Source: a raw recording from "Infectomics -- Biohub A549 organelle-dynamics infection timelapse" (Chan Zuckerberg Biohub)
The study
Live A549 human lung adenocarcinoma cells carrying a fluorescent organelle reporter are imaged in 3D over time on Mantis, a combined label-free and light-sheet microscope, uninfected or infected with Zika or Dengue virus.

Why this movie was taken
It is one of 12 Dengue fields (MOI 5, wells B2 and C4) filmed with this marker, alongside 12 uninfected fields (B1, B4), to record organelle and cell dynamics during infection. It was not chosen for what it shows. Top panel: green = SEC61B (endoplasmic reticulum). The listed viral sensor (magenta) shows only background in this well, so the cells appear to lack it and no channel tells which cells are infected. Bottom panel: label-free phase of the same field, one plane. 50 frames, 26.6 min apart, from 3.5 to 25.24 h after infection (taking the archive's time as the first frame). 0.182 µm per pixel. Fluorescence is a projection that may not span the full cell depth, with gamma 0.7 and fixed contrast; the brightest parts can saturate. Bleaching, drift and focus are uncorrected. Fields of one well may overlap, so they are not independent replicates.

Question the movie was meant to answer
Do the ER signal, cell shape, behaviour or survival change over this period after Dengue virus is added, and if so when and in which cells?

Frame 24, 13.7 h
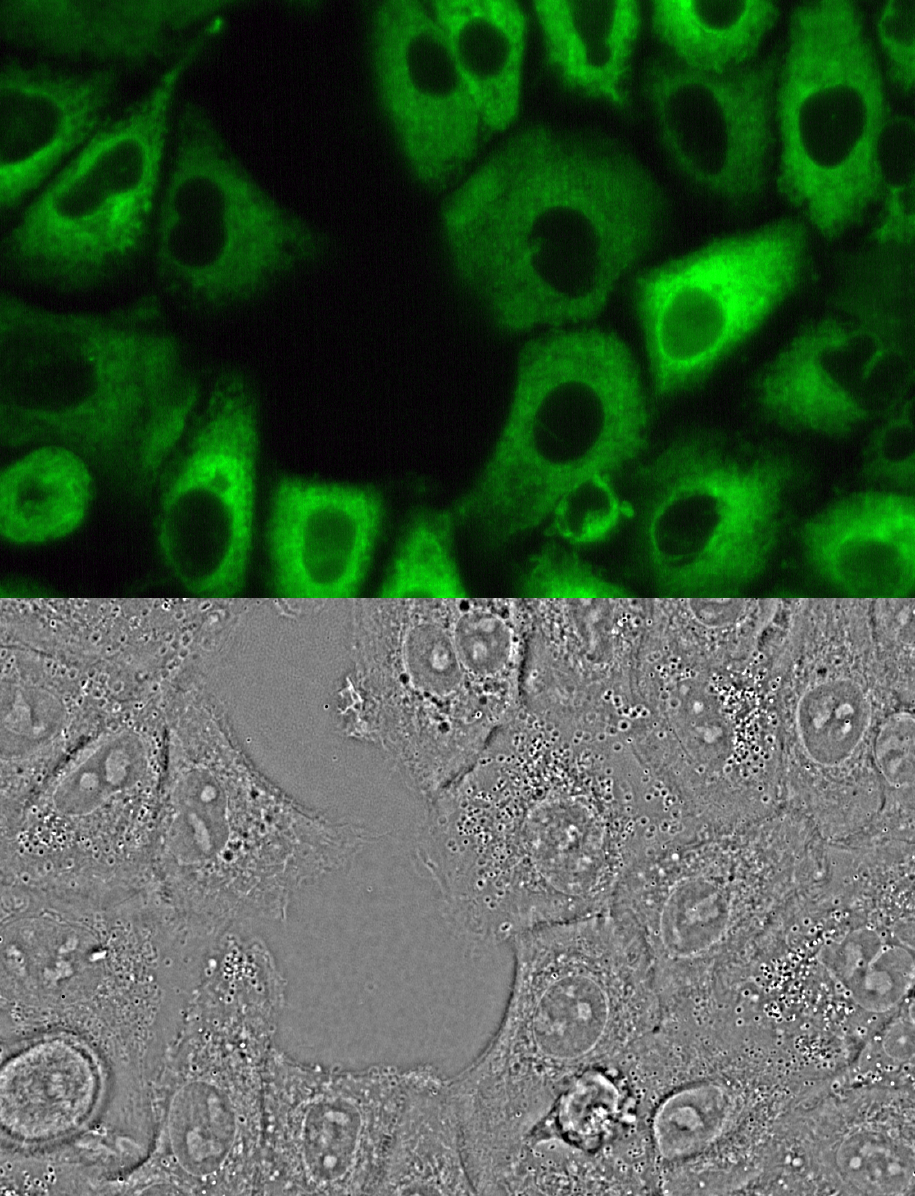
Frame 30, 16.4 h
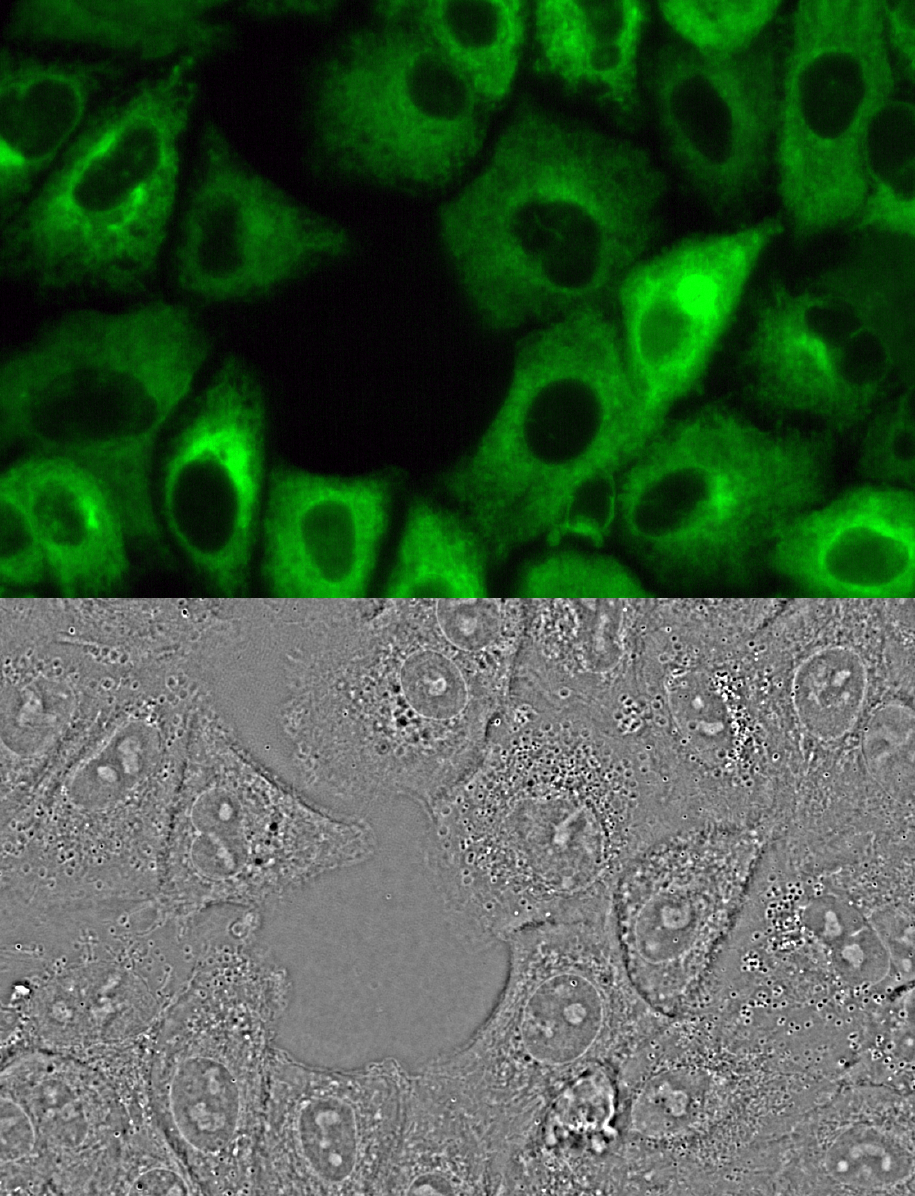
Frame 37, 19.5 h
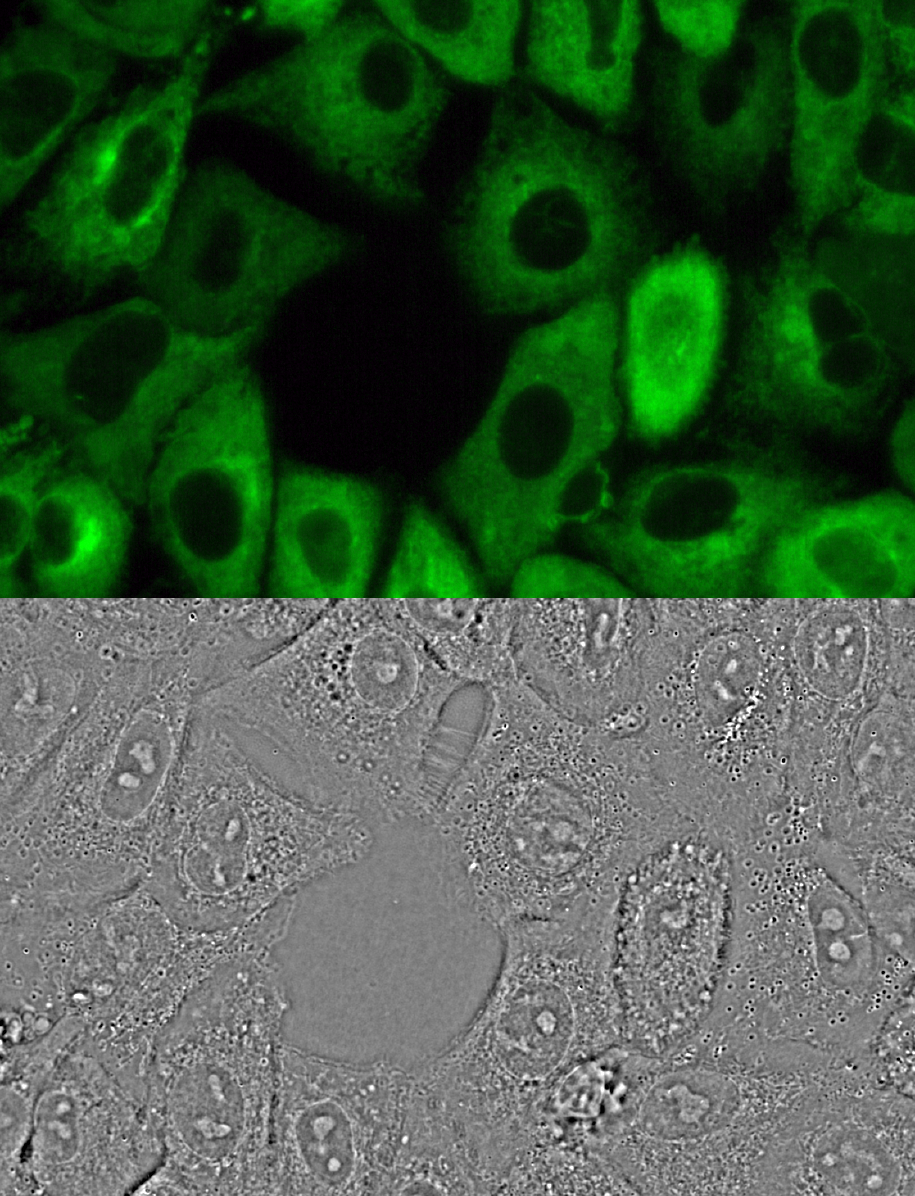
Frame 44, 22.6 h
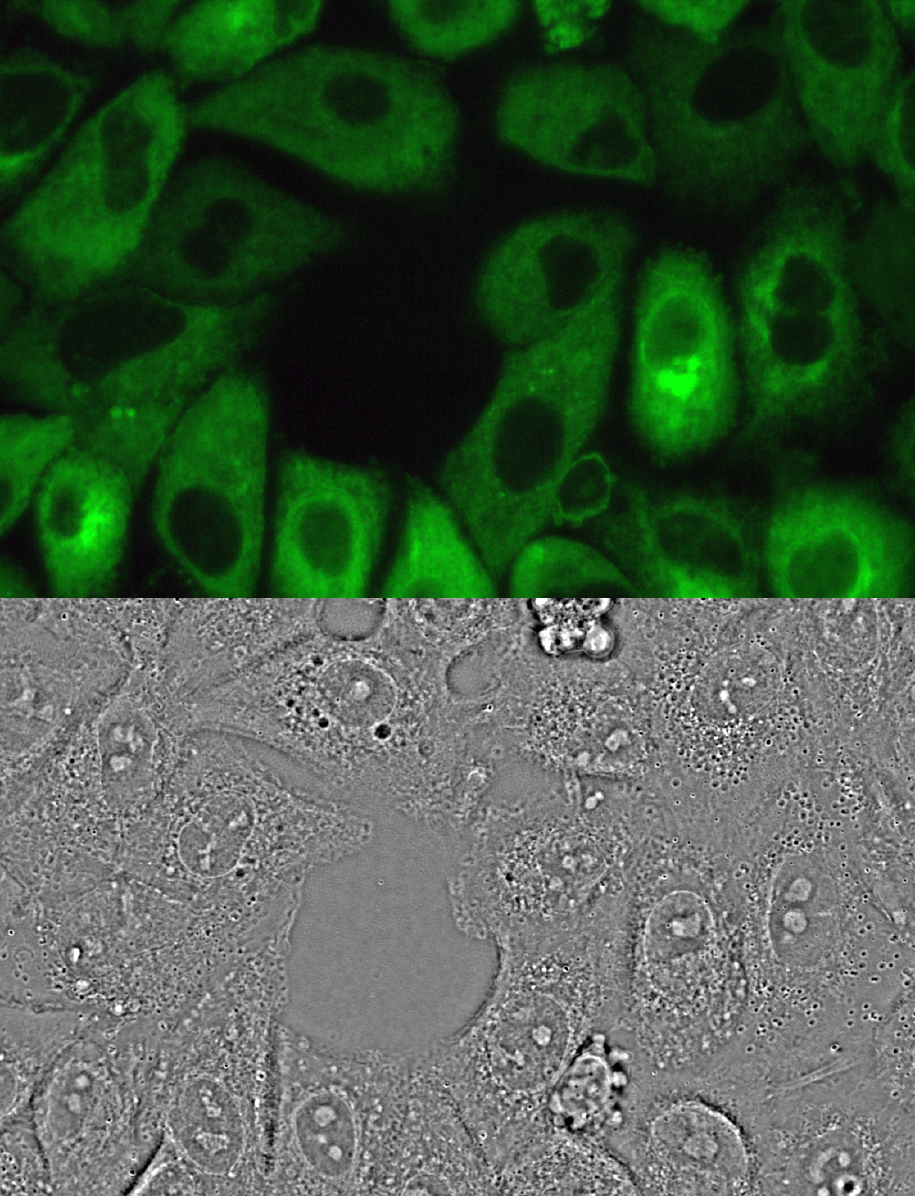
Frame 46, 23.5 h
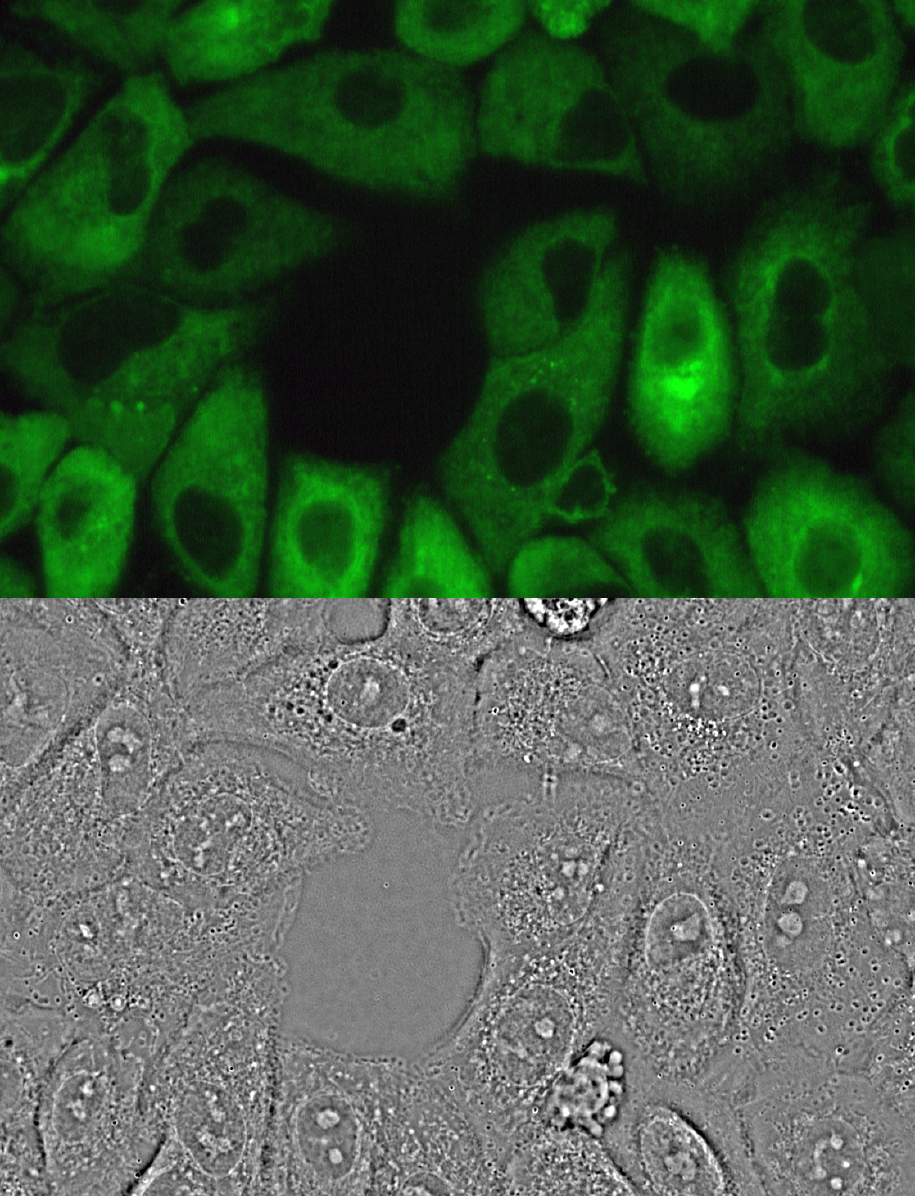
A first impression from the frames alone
The cell that dies at 23.9 h earlier carried a long-lived perinuclear ER crescent, which weakens before collapse. Seen: by position, the cell that blebs at 23.9 h is the lower-right cell that spread again at about 12.8-13.7 h and then held a bright SEC61B crescent beside its nucleus, clear at 15.0-17.7 h and again at 20.8-22.1 h. The crescent is weak or small at 22.6-23.5 h, just before collapse. The notes treat the death and the ER concentration separately. Inference: ER compaction followed by dispersal could precede death, whether from viral load or ER stress; the brightest cell's patch also broadens at 24.4-25.2 h while it stays alive. One cell, identity followed by position near the field edge, and focus affects crescents.

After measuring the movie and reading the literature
ER clump's loss does not reliably precede death
In lung cells exposed to dengue virus, the endoplasmic reticulum can gather into a bright clump beside the nucleus that later fades or scatters; of eight such cells followed here, four were still alive when last seen, so one cell's loss of its clump shortly before dying is not evidence that the loss announces death.

What could not be tested comes first: no census of all cells, no depth check on the projection, no infection readout in well B2. The claims below concern eight chosen cells in three fields of that well, which may overlap.

The first reader saw correctly. The lower-right cell that blebs at 23.9 h is the cell followed by position: two nuclei share the corner until frame 46 and only the left one remains. Its SEC61B crescent is real. Relative to field mean it was 5.1-5.9 at 14.6-17.7 h, 3.8 at 19.5 h, up to 6.1 at 21.7 h, and 3.4 at 23.0-23.5 h. Defocus, the field edge and hand-seeded contours weaken the exact size, and the equal earlier dip recovered without death. The earlier 'spreading' is the end of a mitosis.

The inference that dispersal precedes death is not supported. Of eight cells that lost a clump, three died afterwards (two within an hour, one 4 h later), one re-formed its clump and died with it still present, and four were alive when last seen, 1.8 to about 6 h later. Another cell died with no bright clump. Three of eight is compatible with a raised risk, and survivors may have died later; the data simply do not show that loss announces death.

In four of eight, most of the peak fell in one 26.6 min interval. Some measurements cut against a pure clump loss: in one survivor the peak-to-median ratio changed little (2.68 to 2.36), in another cell it rose (about 2.1 to 2.8), and one step coincides with a brightness change at frame 46. Neighbours kept their clumps in the same frames, so whole-field focus is unlikely, but a clump leaving the projected slab, or a cell flattening, could have produced a step.

Viral cause is inferred. Field contrast rises in three of three Dengue B2 fields and falls in two of two controls, but it is flat in the one C4 field, where the sensor enters nuclei, and one control starts higher than the main movie ever gets. By eye, blebbing deaths occur in four of four Dengue fields and none of two controls at the frames sampled.

Perinuclear ER concentration in flavivirus infection is established: dengue (PMC9640912) and Zika, where smaller clusters also disappear (PMC10754076). What may be new is late loss of the clump in single cells, with one re-formation. The archive has no paper. A decisive test would score every clump, its loss and every death in sensor-bearing cells from full z-stacks at 5 min intervals, with a caspase dye.

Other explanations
1. Dispersal precedes death as a rule: about 0.1. For: 3 of 8 die after loss, two within 1-2 frames. Against: 4 of 8 alive when last seen, 1 of 8 dies after re-forming it, 1 other dies without one. Deaths after filming cannot be excluded, and a modest rise in risk is not excluded.
2. In this cell the weakening is an early step of its own dying: about 0.2. For: timing, gradual loss. Against: phase at frame 46 shows a flat, spread cell, and an earlier equal dip recovered.
3. Focus or projection depth: about 0.2 for this cell (edge, sharpness fall, frame-46 shift). For the other cells it is not excluded: neighbours keep clumps in the same frames, which argues against a whole-field focus shift, but a clump moving out of the projected slab in one cell would look the same.
4. Post-mitotic ER re-organisation: about 0.1. It could explain the early crescent; control daughters show uneven rims; it does not explain the second rise at 20-22 h.
5. Different neighbour: under 0.05.
6. Bleaching alone: unlikely; values were divided by field mean and neighbours do not step down together.

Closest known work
Nearest opened: PMC9640912 (targeted passages): dengue, live ER reporter; perinuclear ER signal rises over 20 h, correlates with the infection reporter, not in mock. Same virus family member and readout. Differs: population averages; no loss or re-formation in the passages read.
PMC10754076 (targeted passages): Zika, live ER; clusters form, most disappear and a central perinuclear compartment is established. Same: live perinuclear concentration, and clusters that disappear. Differs: the small clusters vanish as the central one matures, at 2 h intervals; word searches for dispersal, apoptosis and death found nothing on death.
Not opened (abstracts only): PMC11915877, PMC7708840, PMC3366941 on flavivirus ER rearrangement; PMC10505911 on a reversible perinuclear ER compartment in proteotoxic stress.
Left as possibly new: late loss of the clump in single cells and one re-formation.

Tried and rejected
Automatic nuclear contours failed in several frames from 36 on and were replaced by hand-seeded ellipses. Static boxes in field_B_2_002000 were contaminated by neighbours for two cells and were replaced by hand-placed circles. The field-contrast run crashed on a frame with no usable signal and was repeated skipping dark frames. One script failed on an import. Not done: census of all cells, control clump scoring by the same per-cell measure (controls were judged by eye and by the field index only), z-depth check, infection status per cell.

